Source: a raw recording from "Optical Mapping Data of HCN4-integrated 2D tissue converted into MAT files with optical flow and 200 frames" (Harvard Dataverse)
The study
A data deposit of 25 high-speed optical mapping recordings of cultured 2D cardiac tissue described as HCN4-integrated (HCN4 is a pacemaker channel), with optical-flow variables computed from them (not shown here). The project README lists neonatal rat ventricular cardiomyocytes and calcium imaging; both are inferred to apply.

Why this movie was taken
It is one of many recordings, not chosen for its content, and may be uneventful. File-name code 1 is undocumented (probably dish or camera position); most movies sharing a code appear to be repeats of one tissue. One grey panel shows the authors' normalised signal: brighter means higher intracellular calcium (inferred). It shows change over time, not anatomy or single cells. A 3 x 3 pixel filter is listed, and the baseline was removed, apparently by temporal high-pass filtering, so darkening after a bright phase and slow recovery can be artefacts; dark grey may be resting tissue or no tissue. Each of 300 frames averages two stored frames (201-800 of 4000); 164 x 164 px enlarged 2x; fixed contrast -0.4 to 1.0. Frame rate, scale, indicator, HCN4 cell location and any pacing or drug are unknown.

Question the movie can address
How does the calcium signal vary across this tissue and over time, if at all?

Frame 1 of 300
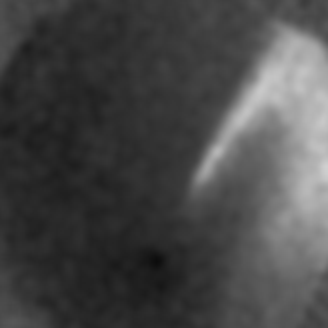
The tissue is a cultured sheet of cardiac cells, probably neonatal rat ventricular myocytes, that conducts as one excitable medium. In such sheets, gap junctions pass depolarising current from cell to cell. Each action potential opens L-type calcium channels, and the calcium that enters triggers further release from the sarcoplasmic reticulum, although this store is still sparse in newborn rodent heart cells, which lean more on calcium entry than adult cells do (PMC11432613). SERCA and the sodium-calcium exchanger then clear it, and the cell stays refractory until it recovers. HCN4 carries an inward current on hyperpolarisation that can drive spontaneous beating, so the recording can show where calcium activity arises and how it travels, though which cells carry the channel is unknown.

The sheet is already mid-activation. Calcium is high in a broad region along one margin and in a narrow arm reaching toward the centre, while most of the remaining tissue is at low signal, either resting or not yet recovered. The arm has a sharp outer border and a softer inner one, which suggests a fast calcium upstroke on the outside and decay behind it, in the intermediate-signal tissue the arm encloses. Because the arm ends within the sheet, this may be the free end of a broken wave, as in re-entry. Uneven conduction or a structural boundary could give the same shape, and one frame cannot show direction.

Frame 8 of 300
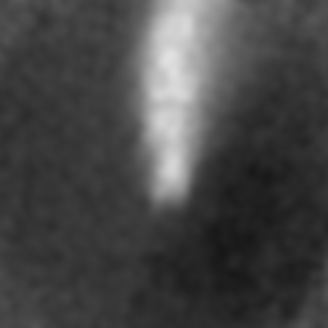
The calcium wave is pivoting about its inner end. Its outer part sweeps through previously quiet tissue, while the free end stays near the centre of the sheet and shifts only a short way. This supports the broken-wave reading: the sharp outer border is the activation front, and the tissue ahead of it was excitable. The pattern fits early re-entry, but a full turn has not been seen, and a wave bending around a line of block could look the same.

The free end probably lags because its few active cells must depolarise many resting neighbours, whereas the outer front is better supplied with current. The active band also thickens, and its tip becomes blunt, so the front is outrunning the recovering tail.

Behind the band, calcium falls across the marginal region that was active earlier, consistent with SERCA and sodium-calcium exchange. The lowest signal there may partly be filter undershoot.

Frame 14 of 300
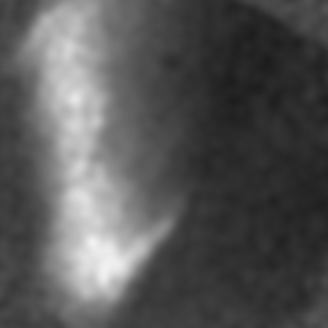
The wave is bending around its inner end, taking on the hooked form expected early in a spiral turn. The main front crosses toward the far margin, while activation near the centre spreads obliquely along a sharp border. This border lengthens much faster than it shifts sideways, and its inner end stays almost fixed. The previous note's idea that the tip lags because too few cells supply current is therefore incomplete.

The tissue across the border had the lowest signal earlier, so residual refractoriness may be slowing or blocking entry there. Its signal is now slightly higher, from recovery or filter rebound. A fixed line of poor coupling would look similar; activation crossing the border would favour a functional cause.

Calcium decays behind the main band, leaving a graded tail. Near the margins, the active band and the post-wave tissue end along curved limits, probably the edge of the sheet, so the unchanging grey corners may hold no tissue.

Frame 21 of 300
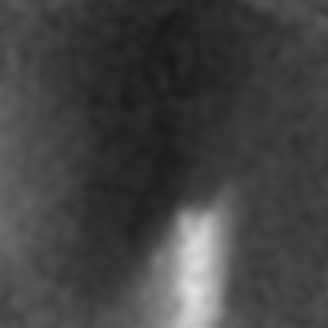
The wave has crossed the outer part of the oblique border and is turning into the tissue beyond it. The limb that hugged this border swings round its inner end, and its outer part travels furthest, until it forms a broad band facing the margin that was active at the start. That crossing argues against a fixed, complete line of block along the whole border, although close to the centre the two sides still activate many frames apart. Entry was more likely delayed by residual refractoriness or front curvature, although weak coupling could also slow it.

The main front, meanwhile, reached the opposite side and its calcium is fading, with no wave seen coming back. Responsive tissue continues up to the limit of the view there, so the front may have run on and ended at a sheet edge that was not recorded. In the recorded tissue only the inner limb survives to carry the activity on, now separated from that fading calcium.

The inner end has shifted modestly forward and become blunt and forked, with a fainter prong on the leading side, probably from uneven recovery or coupling. Tissue just vacated is now darkest, partly perhaps from filter undershoot, whereas tissue ahead has regained signal. Re-entry is more likely, but a full turn is still unproven.

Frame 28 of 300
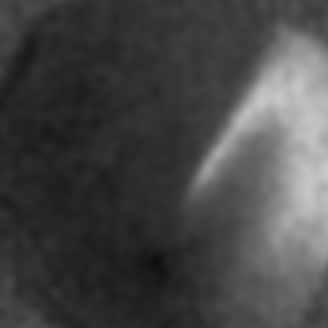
The wave has now completed about one turn, which makes sustained re-entry the best reading: calcium is again high along the starting margin, with a thin arm reaching the centre, much as in frame 1. That suggests a period near 27 movie frames.

The limb swept outward while activation at its outer end ran ahead along the margin. The two fronts left a brief notch of late tissue, then merged. The fork noted earlier was probably the start of the new arm, because its prongs fused into an oblique front that lengthened quickly but advanced little sideways.

The arm's inner end stayed almost fixed. Its line roughly continues the oblique edge of the earlier limb, so the core may be elongated, from residual refractoriness or anisotropic coupling. Slow sideways spread would also keep the arm thin, as recovery follows close behind. Calcium on the opposite margin has meanwhile decayed, and the low-signal tissue ahead of the arm may be recovering for another turn.

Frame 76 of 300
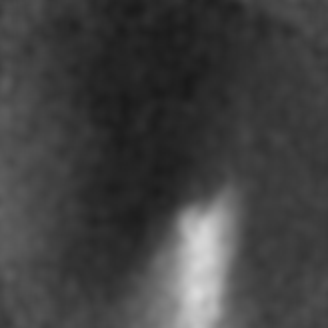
The sheet is sustaining stable re-entry: each turn finds the tissue ahead recovered, so the wave keeps feeding itself without a new focus appearing. Less than two turns separate frames 28 and 76, yet frames 49 and 76 show almost the same forked limb with similar peak calcium. This supports a period near 27 frames and shows no obvious beat-to-beat alternans between those turns.

The fork and the brief notch near the margin recur in the same places, so they are not chance break-ups. Local coupling, fibre direction or a repeatable pattern of recovery could fix them. The inner end again turns within a small central region, probably anchored or held by a stable functional core.

The thin oblique arm advances little at first, then widens and sweeps quickly across the sheet. Direction matters here: away from the pivot, activation runs about two to three times faster along the oblique axis than across it. Anisotropic coupling, for example through aligned cells, probably explains much of the arm's slow sideways start, with residual refractoriness and front curvature adding to it near the pivot. While this circuit runs, its period probably sets the tissue's rate, which would mask any slower HCN4-driven pacemaking.

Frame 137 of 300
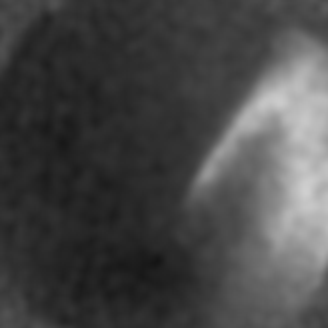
The sheet keeps the same single re-entrant circuit running, without the wave breaking up, terminating or being captured by a second focus in the turn shown. The arm and its marginal lobe are almost where they were 27 frames earlier, and the state at frame 76 recurs at frame 130, two turns later. Calcium peaks also look similar, so recovery still keeps pace with the circuit and there is no sign of strong alternans.

Within a turn, the front repeats one manoeuvre on opposite sides of the centre: its inner end becomes blunt and forked, then activation runs obliquely as a sharp edge that at first spreads sideways slowly. This happens about half a turn apart, along roughly the same line. That mirrored pattern is what an elongated core in directionally coupled tissue should give, since the front is slow whenever it must move across the favoured axis. Incomplete recovery near the core may slow it further, and a short line of weak coupling at the centre remains possible.

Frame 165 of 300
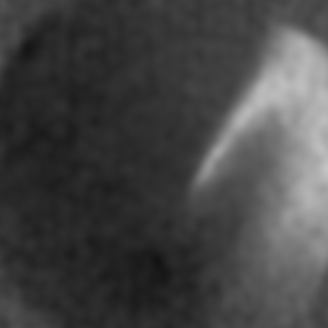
The circuit has completed one more turn with no visible change in how the tissue behaves. These frames are 28 apart, and the wave is back in the same hooked form but slightly later in its cycle: the lobe reaches further along the margin, and calcium behind it has decayed more. That is what a period near 27 frames predicts, so the dimmer marginal band probably reflects phase, not a weaker release or alternans.

This turn also outlines the pivot, which is stretched along the oblique axis. The bright ends of the arms that form on opposite sides of the centre, half a turn apart, lie on the same line but about a fifth of the field's width apart. In the narrow strip between them calcium rises only weakly, and across its middle the two flanks activate about half a turn apart, as expected if the wave runs round a short line of block. That line is probably functional, kept from firing fully by the arrivals on either side in tissue that conducts slowly across the strip. Some of the weak signal may be blur from the flanks, and a thin anchoring defect cannot be excluded, because the signal does not show structure.

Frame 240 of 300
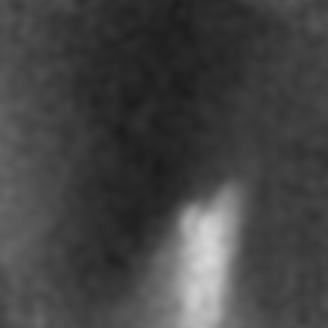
The sheet is still driven by the same re-entrant circuit. Nearly three turns fit in this interval, with no sign of wave break-up, termination or a competing focus in the states shown. The hooked wave of frame 165 recurs at frame 220, two turns later, and the forked limb at frame 213 returns at 240 with similar calcium brightness. The period therefore stays near 27 frames, without strong alternans between those two beats.

The latest turn clarifies the fork. Its trailing prong stays at the pivot and becomes the tip of the new arm, while the leading prong carries activation outward and an oblique front forms between them. Half a turn later, the opposite arm ends at the other end of the same oblique low-signal strip.

The strip and the turning points keep their places from turn to turn. This lack of drift favours a stable elongated core, perhaps pinned by a thin defect, though uniform tissue can also hold a stationary spiral. Slow diastolic calcium loading could go unnoticed because the baseline was removed.

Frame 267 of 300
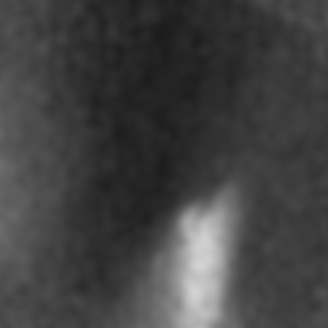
The tissue is still carrying the same re-entrant wave, and one further turn has brought no visible break-up, rival focus or drift of the pivot. The forked limb returns 27 frames later with similar calcium brightness, though its outer front is slightly less advanced and calcium on the opposite margin has decayed a little less. Both differences mean an earlier phase. Since the wave was slightly ahead after 28 frames at frame 165, one steady period between 27 and 28 frames explains both, without the circuit slowing.

This turn also suggests why re-entry lasts. In the tissue beyond the pivot, calcium rises as the front crosses and falls over only a few frames, so most of each cycle is left for clearance and recovery before the next arrival. That probably leaves an excitable gap, meaning recovered tissue ahead of the front, which would help prevent the wave meeting its own tail. Calcium does not measure refractoriness directly, however, and baseline removal may make the decay look quicker.

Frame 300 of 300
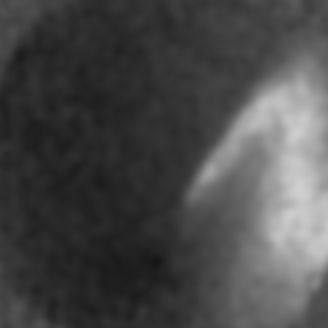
The sheet ends the recording still driven by one re-entrant wave, and the latest turn shows no break-up, termination or second focus. The forked limb recurs slightly later in its cycle after 28 frames, whereas the thin arm and marginal lobe recur at nearly the same stage after 27. This fits the steady period already inferred, and the return to frame 1's pattern implies about eleven turns in all. Calcium again looks equally bright, so release and clearance keep pace with the circuit.

The inner tip barely moves while the outer arm sweeps on. Calcium in the marginal lobe is largely cleared five frames after its bright phase, and that tissue stays quiet until the front returns. This supports an excitable gap, although filtering may exaggerate the decay.

The rhythm therefore needs only the circling wave, with no pacemaker focus. HCN4 could still affect resting potential or excitability, but this recording cannot isolate its role, nor tell a pinned core from a stable functional one.

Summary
The tissue behaves as one excitable sheet, probably neonatal rat ventricular myocytes, in which gap-junctional current would carry excitation and each activated cell would show a calcium rise and fall. From frame 1 to frame 300 it carried a single re-entrant wave turning in one direction around a central pivot. In the first turn, the wave swept toward the opposite side (frames 8-14) and faded there at the limit of the view while its inner limb rounded the pivot (frame 21), then returned to the starting margin by frame 28. The period was 27.3 frames throughout, so almost eleven turns fit the movie. Similar forked limbs at frames 21, 76 and 240 show that the path held. No break-up, termination, rival focus or obvious alternans was seen; peak signal fell by only about 5%. Calcium stayed above half its peak for about 15% of each cycle, probably leaving an excitable gap that let the circuit persist. The core is an oblique strip about a quarter of the field long, where calcium rises weakly and the two flanks fire up to half a turn apart, as around a short line of block.

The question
The movie answers this clearly for pattern and relative timing. Calcium rises at different places in sequence around the central pivot, and the sequence repeats with almost no change. Frames 1-28 show the first turn, and frames 21, 76 and 240 show matching phases. Frame 300 resembles frame 1 at a slightly earlier phase, as a 27.3-frame period predicts. Activation also depends on direction: away from the pivot it spreads about two to three times faster along the oblique axis than across it. It answers only partly for size: normalisation and baseline removal hide absolute calcium, diastolic drift and true decay. Beat rate and absolute conduction speed cannot be given without frame rate and scale. The movie does not reveal HCN4's role or how the re-entry began.

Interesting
First, the core is long and thin, and its axis is close to the direction of fastest conduction. The same axis appears in three other recordings of what looks like the same tissue, including recording 1221, where the wave turns elsewhere. Anisotropic coupling, probably from cell alignment, explains this better than a local flaw, though curvature and slow recovery may add to it. Pacing from several directions, and staining for fibre alignment and connexin 43, would test it.

Second, one spot near the end of the core has the deepest trough and almost the highest peak in the sheet, turn after turn. It stands out in all four recordings, so it belongs to that place and not to this wave. It could be denser cells or larger release, but low resting fluorescence or the normalisation could create it; raw fluorescence and histology would tell.

Third, the pivot does not drift here and lies in nearly the same place in recording 1213, yet in 1221 it has moved and the old core's centre gives a normal calcium signal. A permanent scar there is therefore unlikely, and a functional core is favoured; a weak local preference remains possible. In atrial-derived HL1-6 sheets, too, cores were lines or groups of blocked cells, and restarted re-entry did not return to the same place (PMC6004038). Re-inducing the wave repeatedly and mapping voltage at the core would test this.

